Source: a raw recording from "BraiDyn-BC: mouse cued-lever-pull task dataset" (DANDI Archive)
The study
The collection links cortex-wide calcium activity to movement and behavioural change over 15 training sessions. Water-restricted, head-fixed mice learn to pull a lever with the right forelimb within 1 s of a tone and hold it for water.

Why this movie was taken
It is one of many sessions, here day 8 (86 of 223 trials rewarded), in an awake female VGluT1-Cre::Ai162 mouse, 136 days old. GCaMP6s in excitatory neurons reports population calcium, imaged through the intact skull. Olfactory bulbs are at top, visual cortex at bottom, left hemisphere on the left. Left panel: blue-excited fluorescence. Right panel: blue minus violet dF/F against each pixel's 25th percentile in this clip, -7.5% (black) to +35.5% (white); some blood-flow signal may remain on vessels. The excerpt covers 0-59.4 s in 199 frames, each averaging 9 raw frames (about 0.3 s), so faster events blur. No spatial scale. Tones: 9.7, 21.0, 30.7 s (successful pull; water at 10.0, 21.4, 31.0 s); 36.4 s (pull too short); 3.9, 16.3, 40.8, 48.2, 56.5 s (missed). Pulls also occurred outside trials, e.g. 6.2, 26.4, 43.3, 52.8 s. Licks: 1.1, 9.9-10.6, 21.4-22.1, 30.9-31.7, 36.6-37.3, 42.9-43.5, 58.0-58.3 s. The clip was not chosen for its content and may be uneventful.

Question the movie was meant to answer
How, if at all, does activity across the dorsal cortex vary with tones, lever pulls, licking, water and body movement, and where?

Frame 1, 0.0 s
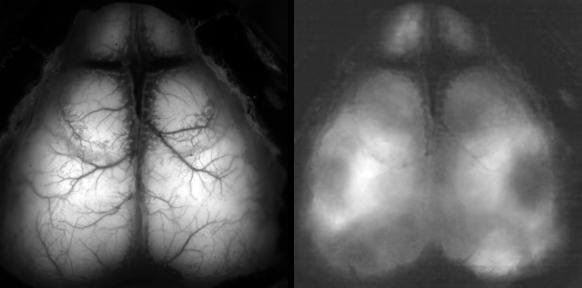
The dorsal cortex of this awake mouse is seen through intact skull, with excitatory neurons in both hemispheres carrying GCaMP6s. When they fire, calcium enters and the indicator brightens, so each point sums spikes and synaptic input from many cell bodies, dendrites and axons, smoothed by the sensor's slow decay. Frontal motor areas lie behind the olfactory bulbs, somatosensory areas behind and lateral to them, retrosplenial cortex along the midline and visual cortex at the back. The lever is pulled with the right forelimb, so its most direct cortical control and touch feedback should involve the left hemisphere; tone, licking, water and arousal may recruit wider networks. The clip tests which of these leave a mark, and where.

The cortex is already active, before any listed tone, pull or lick. Calcium is high in both hemispheres over what are probably limb and trunk sensorimotor areas, more strongly on the left, and in the olfactory bulbs and right posterior visual cortex. Lateral patches, perhaps face or whisker somatosensory cortex, stay low, as does left visual cortex. This regional pattern argues against a uniform brightness shift. Unlisted body movement or spontaneous activity could explain it; one frame cannot decide.

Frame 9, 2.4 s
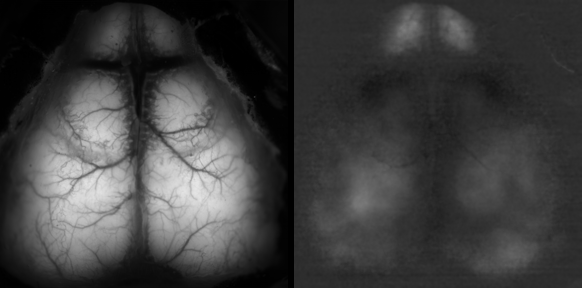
A bout of cortical activity linked to body movement peaks and then ends. Left sensorimotor cortex, probably the limb and trunk areas, gains calcium and stays near its maximum from 0.9 to 1.5 s, while the right posterior visual patch fades early and the low right lateral patch fills in by 1.2-1.5 s. These areas therefore follow separate time courses. A brief pull at 0.7 s and a single lick at 1.1 s fall near the peak, but calcium was already high at 0 s, so neither started the bout. Body movement over these 2 s is 2.9 times its session average, the highest of the clip, so pull and lick may both belong to one larger movement.

Between 1.5 and 2.4 s calcium falls across both hemispheres, leaving weak remnants in the sensorimotor areas and right visual cortex, with lateral frontal cortex lowest. So steep a fall, given slow GCaMP6s decay, suggests that excitatory firing dropped almost together as movement subsided; residual blood-flow signal could deepen it. The olfactory bulbs stay active, which argues against a global light change and suggests separate drive, perhaps sniffing.

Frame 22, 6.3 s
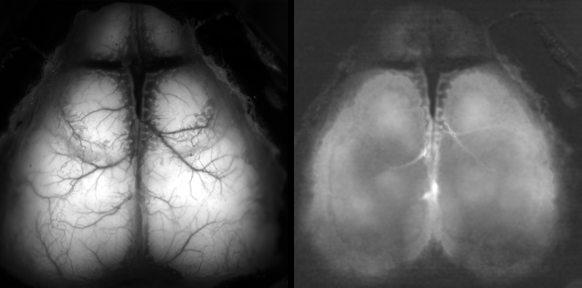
The cortex goes through two cycles of low and high excitatory activity, the second ending in a burst at the unprompted 6.2 s pull. At 3.0 s frontal and lateral cortex fall silent while both visual areas and the olfactory bulbs stay active. Calcium has risen across both hemispheres by 3.6 s, so the missed tone at 3.9 s did not start that rise. Activity then drops again, with frontal cortex low by 4.8 s, the lateral patches by 5.1 s and somatosensory cortex by 5.7 s, while the midline is spared. Body movement is half its session average over 4-6 s.

The burst starts selectively. At 6.0 s, a frame that spans pull onset, paired medial frontal foci, the lateral patches and retrosplenial cortex light up while limb-trunk cortex lags. In other mice, whisking without walking engages barrel and retrosplenial cortex (PMC11136495), so whisking with the pull is a plausible guess. By 6.3 s activity is broad and bilateral. The midline sinus and its veins also brighten, evenly and under violet light too, so they probably hold less absorbing blood; this makes the burst's size uncertain, and vertical brain movement could add.

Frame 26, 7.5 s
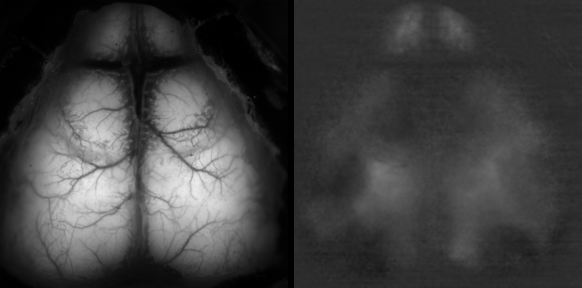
The burst around the unprompted pull moves from frontal to parietal cortex, then dies away. The paired motor foci of 6.3 s merge into a broad bilateral signal by 6.6 s, while calcium peaks farther back in probable hindlimb and trunk somatosensory cortex and in a small left focus behind and lateral to it. This order fits motor output followed by body-touch and posture feedback, and body movement is 2.3 times its session average over 6-8 s, though slow GCaMP6s and 0.3 s averaging leave causality open. The sinus and veins lose their brightness by 6.6 s while the tissue stays bright, so whatever brief vascular or brain-position change affected them, the cortical burst itself is probably real.

Decay is uneven: the left lateral patch, perhaps whisker cortex, drops first at 6.9 s, the right follows by 7.2 s, and frontal cortex is nearly quiet by 7.5 s. The left parietal area outlasts them. Meanwhile the olfactory bulbs brighten, again separate from the neocortex, possibly through sniffing.

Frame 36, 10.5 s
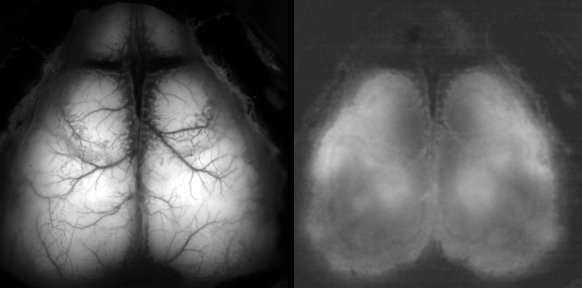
The cortex moves from a brief spontaneous upswing, through a lull, into a strong response around the first rewarded pull. A diffuse, mainly non-visual rise at 8.1-8.4 s is gone by 9.0 s, and by 9.6 s lateral cortex and two small, paired parietal areas are at their lowest. The olfactory bulbs fall later than the neocortex, then stay low as the burst begins.

By 9.9 s, just after the tone and as the pull starts, calcium rises across both hemispheres, with frontal motor and lateral foci, while the parietal pair lags. By 10.5 s this pair, probably hindlimb or trunk somatosensory cortex, is strongly active. So is an anterolateral band, probably mouth and forelimb sensorimotor cortex, while medial frontal cortex is weaker. The response is not larger than the earlier bouts overall, but it favours the anterolateral band more. The bilateral symmetry suits licking and body adjustment better than a right-forelimb command alone, with late parietal recruitment perhaps reflecting body feedback. Tone, pull, water and licking fall too close together to separate, and arousal may add to the widespread rise.

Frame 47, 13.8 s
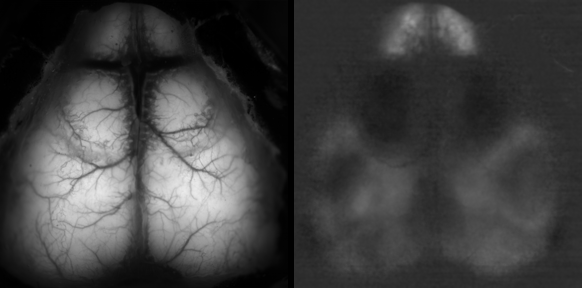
The cortical response to the rewarded trial breaks up, and a second, more posterior bout follows with further small pulls and body movement but no new tone or lick. Licking stops at 10.6 s, and the anterolateral band, probably mouth and forelimb sensorimotor cortex, fades by 11.1-11.7 s while the parietal pair outlasts it. This order fits a link between the band and pulling or drinking.

A compact left focus, apparently the one seen at 6.6 s, brightens at 11.1 s, around a brief pull at 11.0 s, and stays bright as its surroundings fall. It peaks at 12.6 s, with another brief pull, during a renewed rise in both hemispheres that leaves frontal cortex weak. Its small, one-sided form may mean local input from the right limb, trunk or whiskers. Body movement stays at 2.3-2.7 times its session average over 10-14 s, so whole-body feedback could sustain the broader somatosensory rise. Right visual cortex peaks later, at about 12.6-13.2 s.

By 13.8 s frontal motor and midline retrosplenial cortex are quiet, with weak parietal and visual remnants. The olfactory bulbs, back on by 11.1 s, stay active, again independent of neocortex.

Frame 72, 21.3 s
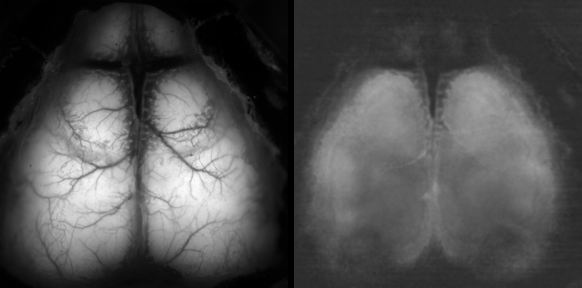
The cortex goes quiet, then builds a frontal-dominated state that starts before a missed tone, recurs after it and precedes the second rewarded trial. By 15.0 s almost all areas are near baseline and visual cortex is below it. At 15.6 s paired frontal motor, anterolateral and lateral areas light up, about 0.7 s before the missed tone at 16.3 s, so the tone did not evoke this. Activity fades by 17.1 s; at 17.4 s the frontal pair returns while parietal and visual cortex fall to their lowest so far, reversing the 13.8 s pattern.

Frontal and lateral calcium strengthens by 18.6-18.9 s without pulling or licking. Body movement is only 0.4 of its session average from 16 to 20 s, so posture is an unlikely driver; whisking, arousal or preparation fits better. Since the 16.3 s tone was missed, frontal activity alone does not ensure a pull. Blood absorption is unlikely to explain the posterior low, because the violet-excited signal is raised there.

By 20.1 s posterior cortex partly recovers and a left lateral patch, perhaps whisker cortex, brightens, before the 21.0 s tone. At 21.3 s, around the pull, activity is widespread and bilateral, with visual cortex weaker. Slightly bright midline vessels make its size uncertain. The olfactory bulbs remain weak.

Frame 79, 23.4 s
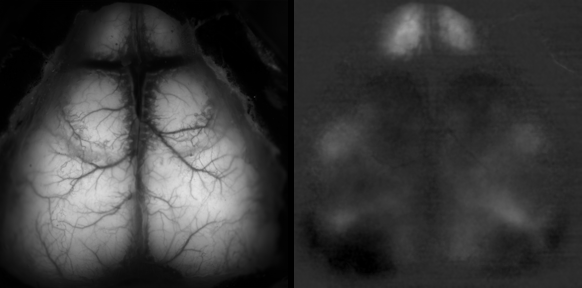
The second rewarded trial repeats the first one's order: frontal motor and lateral cortex lead, then the probable hindlimb-trunk pair joins by 21.6 s and stands out most at 21.9-22.2 s, as medial frontal calcium falls. The repeat strengthens the link to pulling and drinking, with parietal recruitment perhaps from body feedback, though reward and arousal remain possible. Midline vessels lose their brightness by 21.9 s while the tissue stays active, so the response is not just a vascular or movement artefact.

The pull and licking end together near 22.2 s, and the anterolateral band shrinks to weak paired lateral patches by 23.4 s. A short second pull follows at 22.6 s. Activity meanwhile shifts to paired streaks at the parietal-visual border, the right one stronger, peaking around 22.8 s. The left streak lies well lateral and posterior to the compact focus of 11.1-12.6 s, so it is a separate area. As a bilateral pair, these streaks fit whisker, trunk or visual-association input better than one-sided touch.

By 23.4 s most neocortex is quiet and left visual cortex is below baseline. The olfactory bulbs climb throughout, again after reward, perhaps through renewed sniffing.

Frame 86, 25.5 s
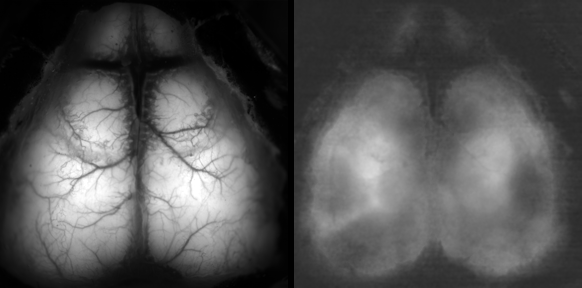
The neocortex drops into its deepest lull so far, then rebounds into a strong bilateral burst with no tone or lick, just before a brief pull. By 24.0-24.3 s almost all of it is below baseline, frontal and lateral areas most. Excitatory firing probably fell together after the reward bout. The olfactory bulbs stay active at 24.0 s but are quiet by 24.6 s, so they again lag the neocortex.

Recovery starts medially. At 24.9 s the paired retrosplenial strips, right parietal cortex and a small left somatosensory spot stand out slightly, and calcium climbs everywhere by 25.2 s. By 25.5 s probable limb and trunk somatosensory cortex dominates, more strongly on the left, while lateral patches, perhaps whisker cortex, lag. The midline sinus stays dark, unlike at 6.3 s, so a vascular or brain-movement artefact is a weaker explanation. The rise begins about 0.6-0.9 s before the brief pull at 25.8 s, so pulling did not start it; preparation, unlisted body movement or arousal could. Somatosensory cortex need not follow frontal cortex, as it did around reward.

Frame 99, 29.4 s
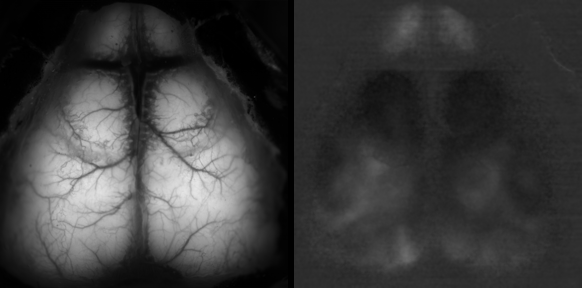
The bilateral burst peaks around the brief 25.8 s pull and the longer unprompted one at 26.4-26.8 s, then shuts down from front to back. Probable limb and trunk somatosensory cortex is already near maximal at 26.1 s, brightest in its left lateral part. The left bias suits right-forelimb use, but the rise began before either pull, and body movement is 2.6 times its session average over 26-28 s, so preparatory or wider body movement is likely. The lateral patches, perhaps whisker cortex, stay comparatively low throughout rather than merely lagging as I suggested; the right one partly fills by 27.6 s.

The parietal pair stays strong at 27.6 s with no listed lick or water, so its recruitment needs neither, which favours movement or posture feedback over drinking. Frontal calcium collapses by 28.2 s and is below baseline by 29.4 s, while parietal and visual areas fade later. A small left posteromedial patch, visual or retrosplenial, now stands out.

The olfactory bulbs climb until about 27.9 s, outlasting frontal activity, so their delayed rise is not specific to reward.

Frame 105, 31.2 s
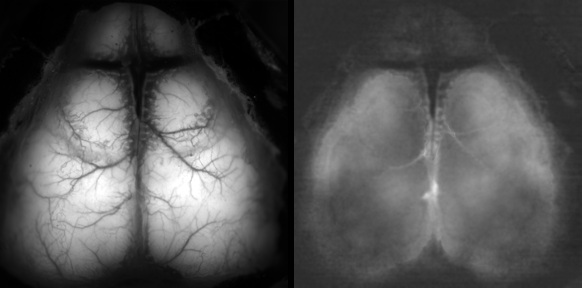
The cortex passes from a deep lull into a third rewarded-trial response. At 29.7 s frontal and lateral areas fall well below baseline. By 30.0 s two compact anterolateral frontal foci light up while probable whisker cortex drops further. They may be anterior lateral motor cortex, linked in other mouse work to planning licks, but no lick is listed here; they fade from 30.3 s, before the tone at 30.7 s. Jaw or facial movement, or a transient spontaneous event, could explain them. Success therefore did not need the sustained frontal build-up seen before the second reward.

At 30.9 s, around the pull and first licks, calcium jumps in frontal, lateral and medial posterior cortex while the parietal pair lags. By 31.2 s the anterolateral band is strong and the pair is filling in, repeating the earlier order. Midline vessels brighten again, so brain movement or blood volume probably inflates the medial signal. The olfactory bulbs, fading since 30.0 s, stay weak.

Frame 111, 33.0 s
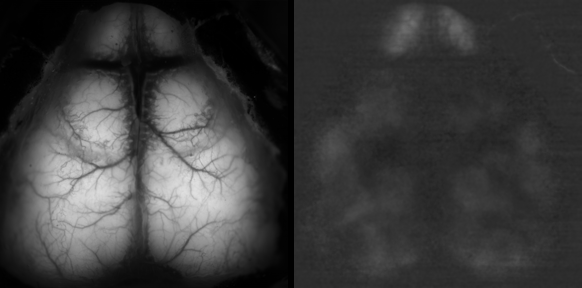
The third rewarded trial completes the same sequence as the first two, then the neocortex shuts down abruptly. The anterolateral mouth-forelimb band is strongest around 31.5-32.1 s, spanning the end of licking at 31.7 s; the lever pull itself continues to 32.1 s, so forelimb effort as well as slow sensor decay could carry it past the last lick. The parietal pair, probably hindlimb-trunk cortex, becomes distinct at 31.5 s, and its right member stays stronger through 32.4 s. That bias fits posture or whole-body feedback better than a right-forelimb signal. Meanwhile medial frontal cortex and probable whisker cortex stay low, the latter most clearly at 32.1 s, so the response is selective rather than uniform arousal. Midline vessels fade by 31.8 s while tissue activity persists, again pointing to neuronal calcium.

Between 32.4 and 33.0 s firing probably drops across all areas. Only a faint left parietal-visual streak appears, so the strong posterior bout after the second reward is not an obligatory sequel. The olfactory bulbs rise from 31.8 s, during the response, and outlast it, perhaps through sniffing.

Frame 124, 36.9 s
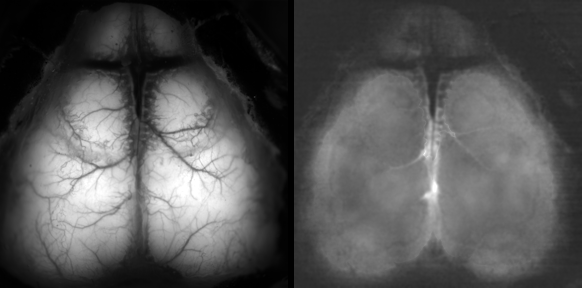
The neocortex sinks into a low about as deep as the one at 24.3 s, rebounds in a selective pattern, then responds to an unrewarded trial. Only the probable hindlimb-trunk pair is faintly active at 33.6 s; visual cortex rises on both sides at 34.2 s. By 34.8 s nearly all other areas lie far below baseline, probably from shared loss of firing. The violet-excited signal is not lowered then, so extra blood absorption is an unlikely cause. The olfactory bulbs fade late again.

From 35.1 to 35.7 s, with no listed tone, pull or lick and body movement below average, paired medial frontal foci and the lateral patches light up together, with retrosplenial cortex early, while the limb-trunk areas stay relatively low. This repeats the 6.0 s pattern. In other mice, whisking without walking engages barrel and retrosplenial cortex (PMC11136495), so whisking is a plausible guess. By 36.3 s this fades, leaving medial strips and left visual cortex.

At 36.9 s, after the tone and during the short pull and licking, calcium is broadly raised on both sides. Water is therefore not needed for a widespread response, but bright midline vessels, probably holding less blood, make its size uncertain.

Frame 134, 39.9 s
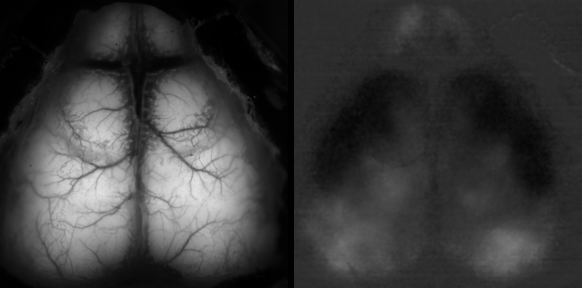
The unrewarded trial drives the same sequence as the three rewarded ones, so neither water nor its taste is needed: pulling, licking, the tone or arousal can account for it. By 37.5 s, just after the pull and last lick, excitatory neurons in the anterolateral mouth-forelimb band are strongly active, more on the left, which suits the right-forelimb pull. The hindlimb-trunk pair stands out most at 37.8 s as the band fades, this time with its left member stronger, so the right bias of the third reward is not fixed. Medial frontal and probable whisker cortex stay lower. Midline vessels have already dimmed, so this pattern is mainly neuronal.

Frontal calcium drops by 38.4 s, but the parietal pair lingers to 39.3 s, with a small second rise near 39.0 s, and right visual cortex brightens and persists. Continued posture adjustment or visual input could sustain them; body movement stays above average over 38-40 s. By 39.9 s frontal and lateral areas are far below baseline, leaving mainly both visual cortices, right stronger. The olfactory bulbs again rise late, clearest around 38.1-38.4 s, so reward is not required for that either.

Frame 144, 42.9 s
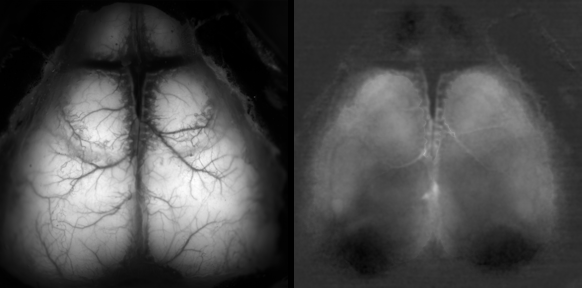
The neocortex rebounds weakly around a missed tone, sinks again, then enters a strong frontal-lateral burst as an out-of-trial pull and unrewarded licking begin together. Paired frontal areas and the small parietal pair have already recovered by 40.5 s, and the diffuse rise at 40.8 s, which could include some tone response, is gone by 41.4 s except for a left lateral patch. Body movement is half its session average over 40-42 s. A tone without a pull or licking thus leaves little lasting mark here, which makes movement or engagement the likelier driver of the large trial responses.

By 42.0-42.3 s lateral and visual areas are well below baseline, yet two anterolateral frontal arcs light up about 0.6 s before the pull and licks of 42.9 s. They resemble the 30.0 s foci, which preceded the tone, pull and licks, so they could take part in preparing either mouth or forelimb movement. At 42.9 s activity spreads through frontal and lateral cortex, while the parietal pair lags and both visual cortices stay low. Bright midline vessels, probably holding less blood, make the medial signal uncertain.

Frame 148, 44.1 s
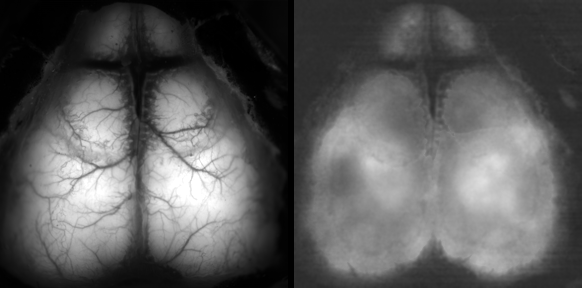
Repeated pulling with licking outside a trial drives the same front-to-back sequence as the trials do. The last tone was over 2 s earlier and no water comes, so a fresh tone is not needed, and movement, with arousal, becomes the stronger explanation. At 43.2 s, between pulls at 42.9 and 43.3-43.5 s, excitatory activity spans frontal and lateral cortex and the right hindlimb-trunk area begins to emerge. By 43.5 s, as licking ends, both members of this pair stand out and medial frontal calcium falls. The right member stays stronger to 44.1 s, during a third pull at 43.9-44.3 s that has no licks. The late parietal signal can therefore accompany pulling without licking, and its right bias favours posture or whole-body feedback over a right-forelimb signal.

The response is selective: the left lateral patch, perhaps whisker cortex, stays lower than its surroundings at 43.8-44.1 s. Visual cortex climbs steadily from its deep low, possibly through visual input or general arousal. Midline vessels dim by 43.8 s as the parietal signal grows, so that growth is probably neuronal. The olfactory bulbs rise late once more, from 43.8 s.

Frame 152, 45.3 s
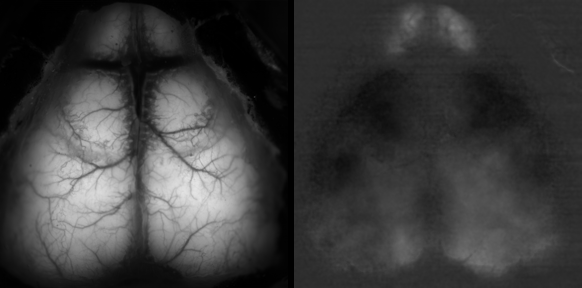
The bout that accompanied out-of-trial pulling and licking ends from front to back, as the 26.4 s pull's did. Right hindlimb-trunk cortex still holds its calcium at 44.4 s, just as the last pull (43.9-44.3 s) ends and almost a second after the last lick, and activity extends back to the right parietal-visual border. Continued pulling explains much of this persistence without licking, with posture, trunk or visual input, arousal and slow sensor decay as possible additions; body movement is 1.5 times its session average over 44-46 s.

Frontal calcium is already weaker by 44.7 s, then nearly all areas drop by 45.0 s, so excitatory firing probably fell together. By 45.3 s lateral frontal cortex and the left lateral patch are below baseline, perhaps deepened by blood absorption, while medial frontal cortex is less affected. Weak right parietal and bilateral visual activity remains, including the left posteromedial patch of 29.4 s. The olfactory bulbs are strongest at 44.7-45.0 s and only begin fading now, again outlasting neocortex without reward.

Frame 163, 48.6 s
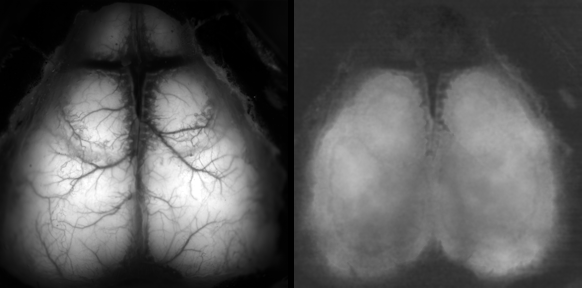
The cortex cycles through brief states without any listed pull or lick, then enters a strong, nearly cortex-wide burst at a missed tone. After a lull at 45.6 s, a diffuse rise at 46.2 s fades and leaves excitatory neurons in posterolateral visual cortex active on both sides at 46.5 s. By 46.8 s activity shifts to paired anterolateral frontal foci, like those of 30.0 and 42.3 s. No lick or pull is listed within seconds and body movement is half its average, which weakens a movement-preparation reading; facial movement or spontaneous activity fits too.

After another lull, medial frontal and lateral patches light up together by 48.0 s while parietal and visual areas stay low, repeating the possible whisking pattern of 6.0 and 35.7 s. This is too close to the 48.2 s tone to be called evoked. By 48.6 s calcium is high everywhere, with the left lateral patch among the strongest. A large response therefore needs no pull or lick: arousal, whisking, other body movement or the tone could add to this burst. The olfactory bulbs, lowest around 47.4-48.0 s, remain weak.

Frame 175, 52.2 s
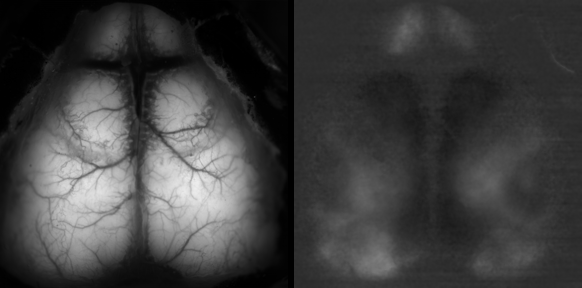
The burst at the missed tone becomes a sustained bout lasting about 3 s, stronger across the cortex than any of the three rewarded responses, with no listed pull, lick or water. It outlasts the tone too long for a brief auditory response with slow sensor decay. Body movement rises to 1.4 times its session average over 48-50 s and 2.7 times over 50-52 s, so unlisted movement of the body, with arousal, probably keeps excitatory neurons firing. From 49.2 s calcium concentrates in probable limb and trunk somatosensory cortex, brightest in its left lateral part, with the right parietal area matching it by 51.6 s. The lateral patches weaken meanwhile, right first, so whisking may fit the onset but explains the sustained phase less well; posture or limb movement fits better. In other mice, walking likewise favours motor and limb somatosensory cortex (PMC11136495). The midline sinus stays dark, so this bout carries little vessel artefact.

Frontal calcium wanes by 51.6 s as visual cortex rises, so the front-to-back sequence needs no listed pull or lick. By 52.2 s firing has probably dropped almost everywhere, leaving weak parietal and visual remnants. Frontal cortex is below baseline just 0.6 s before the next pull. The olfactory bulbs rise late and persist again.

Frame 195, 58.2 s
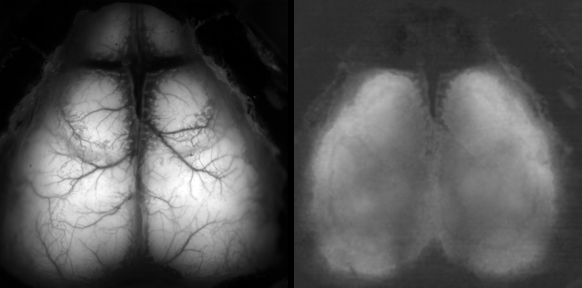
The cortex responds only modestly to the unprompted 52.8 s pull, then passes through two strong bursts separated by a deep low. At 53.1 s the hindlimb-trunk pair, right slightly stronger, and left posteromedial patch stand out while frontal calcium stays weak. A pull alone therefore need not bring a large frontal response, and bright midline vessels may inflate even this one.

After a lull at 54.3 s, the paired medial frontal and lateral patches light up from 54.6 s, right side first, repeating the possible whisking pattern of 35.7 and 48.0 s. Body movement is only 0.3 of its session average over 54-56 s, which favours a whisker, facial or internal source over posture. Frontal and lateral cortex are broadly active by 55.8-56.1 s, before the tone. Since this burst needs no tone, the similar one at 48.6 s probably owed little to its tone.

By 57.3 s, after the missed 56.5 s tone, only visual cortex stands out. At 58.2 s, during an out-of-trial pull with unrewarded licking (58.0-58.3 s), the anterolateral band is intensely active on both sides and the parietal pair weaker. Dim midline vessels favour a real response, but forelimb, mouth and arousal contributions cannot be separated. The olfactory bulbs stay low.

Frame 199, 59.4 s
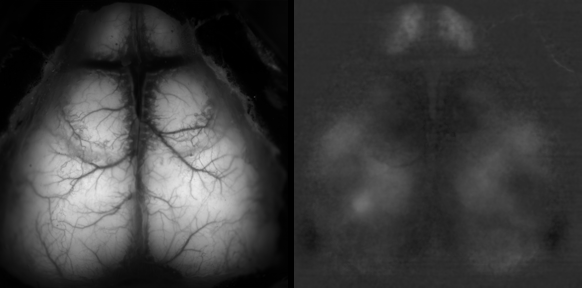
The pulling and licking bout ends with the front-to-back sequence seen around rewarded trials, now outside a trial and without water. The anterolateral mouth-forelimb band stays strong at 58.5 s, just after the pull and last lick, while the probable hindlimb-trunk pair and the small left focus gain calcium. They stand out most at 58.8 s as medial frontal cortex falls. Posture or body feedback following pulling and mouth movement fits this order, though arousal could drive both stages.

By 59.1-59.4 s firing has probably dropped widely. Medial frontal cortex and two posterolateral spots are below baseline, leaving weak parietal, lateral and right visual remnants. The left focus is as bright as the neighbouring parietal area now and outshone it at 12.6 s, yet was far weaker around the second and third rewards. Stronger indicator expression or clearer skull alone would not change that ratio, so the focus probably receives input of its own, perhaps from trunk or whiskers. The olfactory bulbs switch on from 58.5 s and outlast the cortex again.

Across the clip, mean cortical activity follows body movement closely, parietal areas most and frontal cortex least. Tones and water predict it less well, and quiet-body frontal bursts remain unexplained.

